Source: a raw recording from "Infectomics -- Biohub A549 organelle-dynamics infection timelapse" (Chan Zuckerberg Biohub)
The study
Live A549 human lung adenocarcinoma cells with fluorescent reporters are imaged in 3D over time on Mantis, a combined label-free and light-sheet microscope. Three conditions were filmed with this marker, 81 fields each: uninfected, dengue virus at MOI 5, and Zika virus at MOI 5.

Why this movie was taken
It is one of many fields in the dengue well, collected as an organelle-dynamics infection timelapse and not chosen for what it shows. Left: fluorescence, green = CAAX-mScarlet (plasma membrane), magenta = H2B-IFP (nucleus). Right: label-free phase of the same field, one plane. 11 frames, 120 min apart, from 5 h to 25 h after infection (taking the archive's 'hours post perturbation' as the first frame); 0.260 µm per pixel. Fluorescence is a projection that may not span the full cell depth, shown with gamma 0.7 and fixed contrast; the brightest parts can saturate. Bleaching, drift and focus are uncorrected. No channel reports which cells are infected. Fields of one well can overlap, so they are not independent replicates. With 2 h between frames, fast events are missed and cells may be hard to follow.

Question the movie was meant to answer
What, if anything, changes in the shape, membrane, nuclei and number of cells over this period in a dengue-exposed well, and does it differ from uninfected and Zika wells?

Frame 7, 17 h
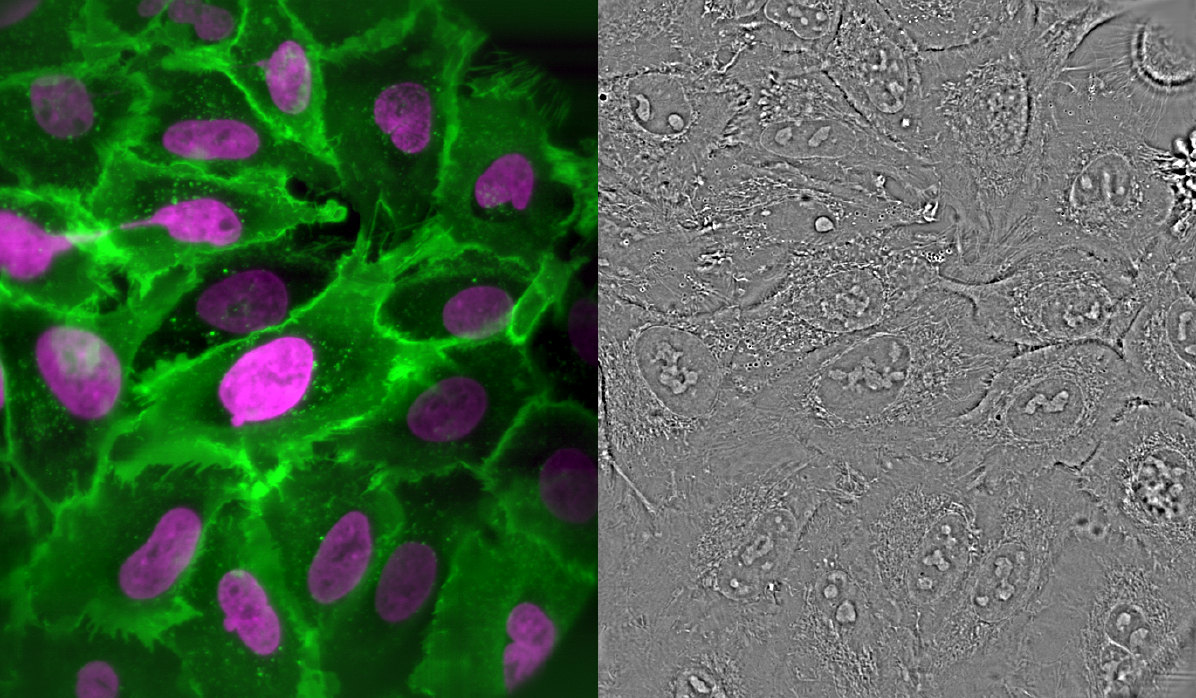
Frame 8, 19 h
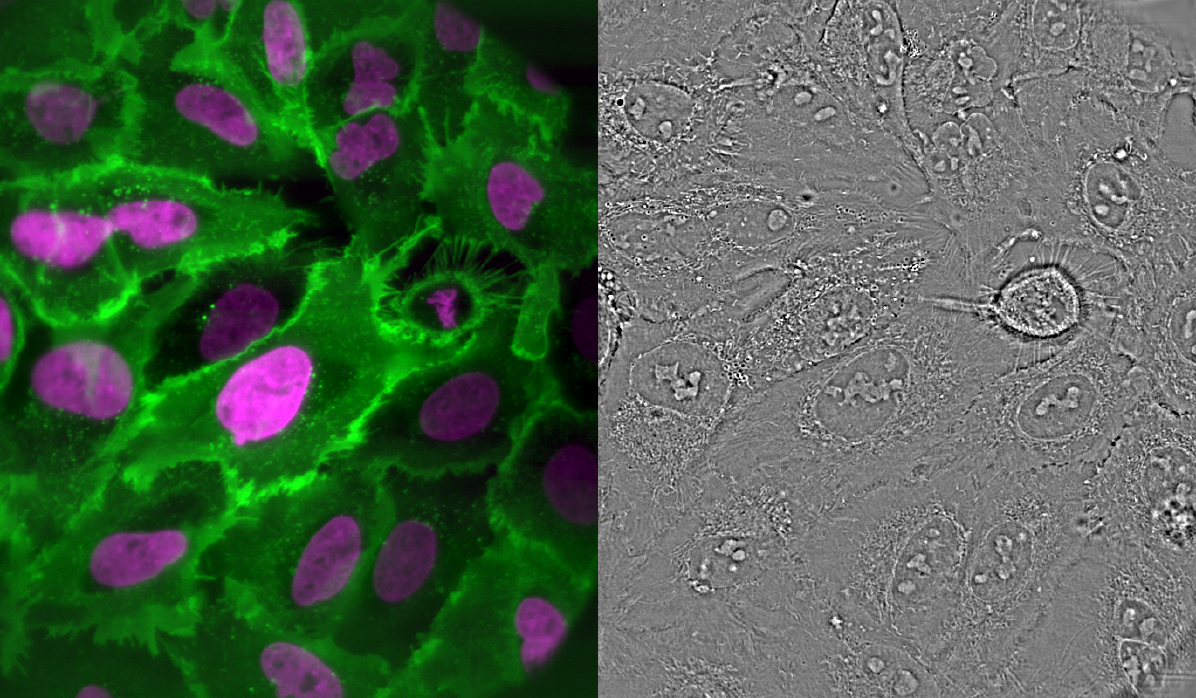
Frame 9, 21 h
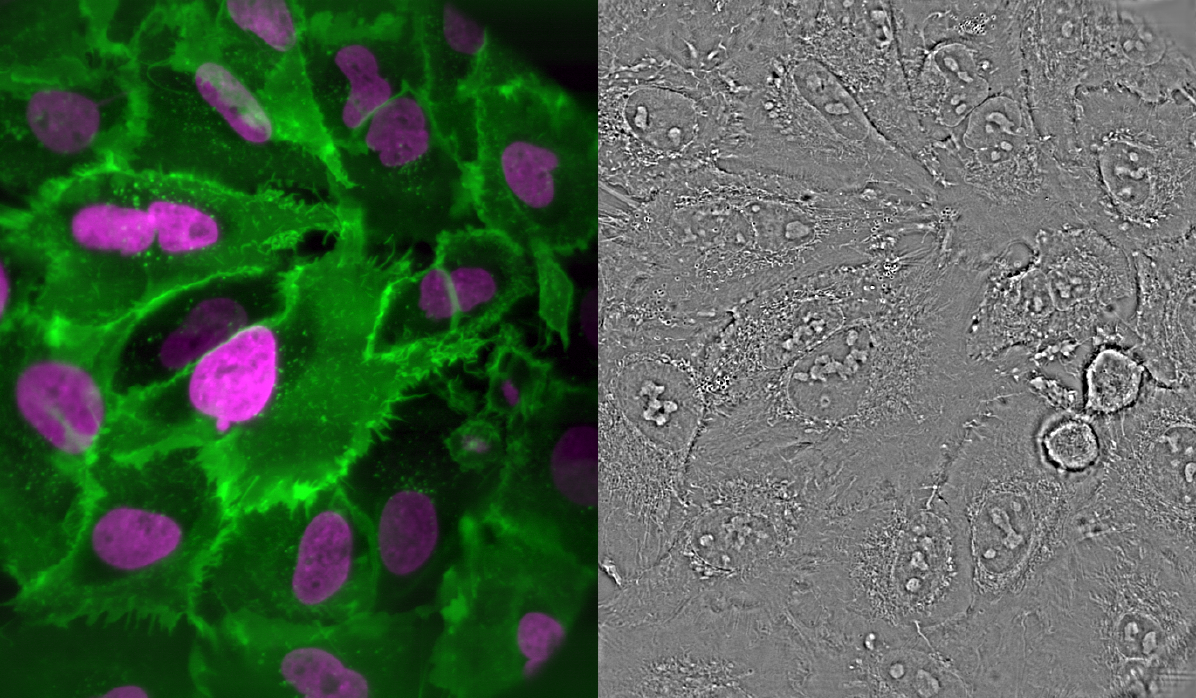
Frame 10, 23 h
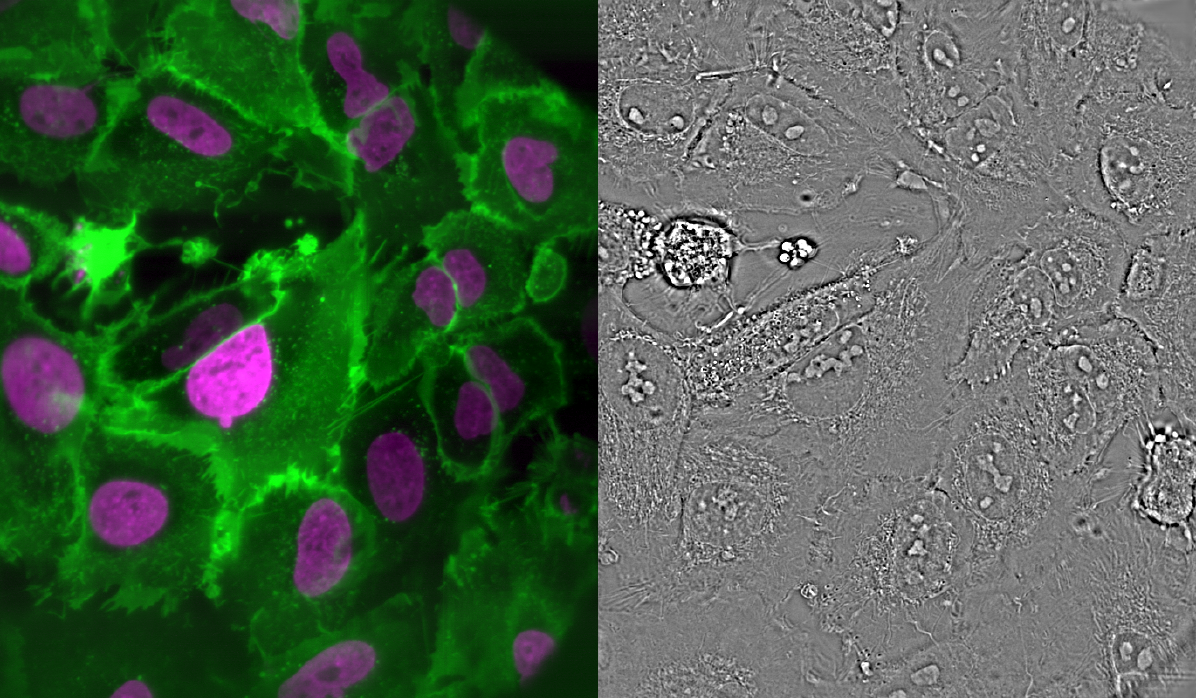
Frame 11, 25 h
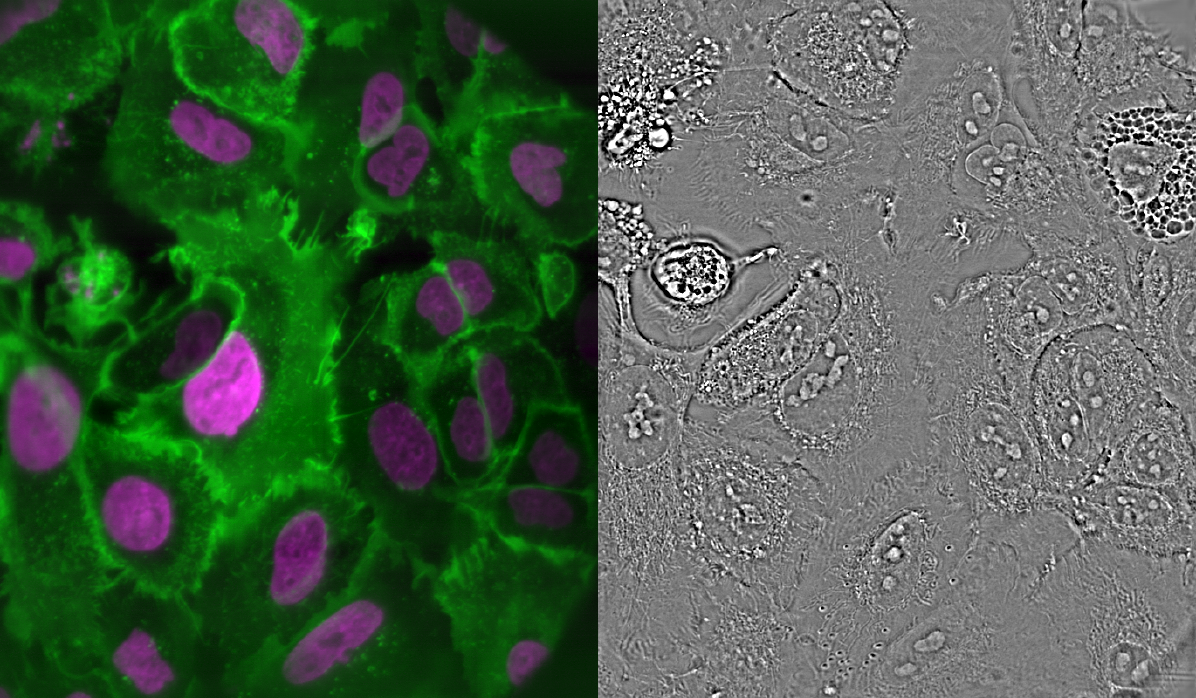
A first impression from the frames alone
Honeycomb vacuolation fills one cell within two hours while its nucleus stays intact. Seen: at 23 h this cell is ordinary in phase. At 25 h close-packed vacuoles surround a notched but intact nucleus, and CAAX does not outline them. Neighbours at the same time are flat and smooth. Known: Zika causes ER-derived vacuolation in other cells. Inference: the cause may be dengue-driven ER swelling, macropinosome or endolysosome swelling, or a methuosis/paraptosis-like state. The all-or-none onset in one cell among normal neighbours suggests a threshold event. The missing CAAX outline could also be reporter absence from internal membranes or imaging depth.

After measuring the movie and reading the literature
Dengue-well cells turn to foam; one may recover
In two of three fields examined from a dengue-exposed well, five cells became packed with watery bubbles late in the film while keeping an intact nucleus, and the only one that could be followed further seems to have lost the bubbles and survived two hours later.

What these data cannot test comes first: no channel marks ER, lysosomes or infected cells, there is one well per condition, and frames are 2 h apart. Cause and compartment are therefore untested.

What is seen is solid. Between 23 and 25 h one cell at the upper right changes from ordinary cytoplasm to a packed foam of watery compartments about 1-3 µm across, while its nucleus keeps its outline and notch. Neighbours in the same plane are unchanged, so focus or reconstruction did not make it. Fixed contrast clips about 1% of pixels at each end, which can exaggerate contrast but not draw closed compartments. The phase is a single plane, so vacuoles could be missed before onset or after apparent recovery; the fluorescence projection could blur away thin rings.

It repeats: 5 cells in 2 of 3 dengue fields, none in 2 uninfected fields, none of this form in 1 Zika field. The main field was chosen for showing it, so the unselected comparison is 1 of 2 against 0 of 3, which is suggestive only.

One of the five could be followed. Honeycombed at 23 h, it matches by nuclear brightness, size and shape a flat cell at 25 h; very dark pixels beside the nucleus are 0.023, 0.195 and 0.039 at 21, 23 and 25 h. A dim-nucleus neighbour that looked ordinary at 23 h died instead. Against this, the full ring round the nucleus is not back to baseline, because or partly because the dying cell lies in it; nuclear signal fell 16%; and a third nucleolus is not seen. Recovery is likely, not shown.

Compartments touch part of the nuclear edge and leave larger cavities at nuclear poles, which favours ER with the perinuclear space. But the measure is high in only 2 of 4 honeycomb nuclei and in one nucleus not called honeycomb. CAAX draws no visible rings, yet correlates faintly with the walls. Macropinosomes and endolysosomes stay open.

The record reports no phenotype. The nearest paper opened is tick-borne encephalitis virus in epithelial Caco-2 cells, with ER-derived vacuoles; Zika vacuolation is described as ending in paraptosis-like death, and dengue vacuolates monocytes. The vacuolation is a new case of a known kind. What may be new is the onset within 2 h in dengue-exposed A549 cells and one apparent reversal.

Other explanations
1. Macropinosome/methuosis or endolysosome swelling, about 30%. For: A549 is KRAS-mutant and methuosis vacuoles are phase-lucent (knowledge; abstract PMC4329815); faint CAAX correlation with walls. Against: no visible rings. The Zika cell's bright CAAX vesicles show the reporter can mark internal compartments, but their match to dark vacuoles is only -0.02 to -0.14, so this control is weak. 2. Mitochondrial or other swelling, about 15%, not testable. 3. As trigger: osmotic, light or well-specific stress rather than virus, about 30-40%. For: sudden, few cells, late, one well per condition. Against: 0 of 2 uninfected fields filmed the same way; neighbours unaffected. 4. Paraptosis-like dying: open for 4 of 5 cells, whose fate lies after the last frame. 5. Focus, reconstruction or splicing artefact for the honeycomb itself, under 3%: restricted to single cells, neighbours sharp. 6. For the recovery, mistaken identity or vacuoles out of plane, about 30%.

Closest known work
Nearest opened: PMC4018392, passages opened: tick-borne encephalitis virus in epithelial Caco-2, vacuoles at 24-72 h from rough ER by electron microscopy, without shrinkage or detachment at 48 h. Same: flavivirus, epithelial line, vacuolation without prompt death. Differs: virus, fixed samples, no single-cell timing or recovery. PMC6971992, passages opened: review saying time-lapse and electron microscopy showed ER-derived vacuoles in Zika-infected cells ending in paraptosis-like death; same sudden massive vacuolation, other virus, ends in death. PMC7508361, passages opened: Zika in human myoblasts, strong vacuolation at 48 h, caspase-independent. PMC8121593, passages opened: dengue exposure vacuolates blood monocytes (82.5% against 24.1% in mock at 24 h); same virus, other cell, no live follow-up. PMC5470047 (Monel et al. 2017): tried, not in the open collection, known only through others. PMC9640912, searched for vacuole terms, no match. PMC11581322, abstract only: BK polyomavirus, transient vacuolation in kidney cells. Left as possibly new: honeycomb onset within one 2 h interval in dengue-exposed A549, and one apparent reversal.

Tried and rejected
First vacuole detector was too loose: it flagged small pits at (578,188) in the main movie; replaced by a stricter rule tuned on visible cells, which finds nothing in mock and one borderline cluster in Zika. CAAX-phase correlation does not separate honeycomb from normal cytoplasm cleanly and leans slightly towards wall signal. Nuclear-rim measure is high in 2 of 4 honeycomb nuclei and in one nucleus not called honeycomb: supportive only. Whole-ring texture of the recovered cell did not return to baseline; the adjacent dying cell lies in the ring, so the left side alone was measured afterwards, a choice made after seeing the first result. Searches for reversible flavivirus vacuolation found no direct match. My first submission said about four cell regions at 25 h and lumens almost all round the nucleus; narrowed to three cells and to part of the edge.

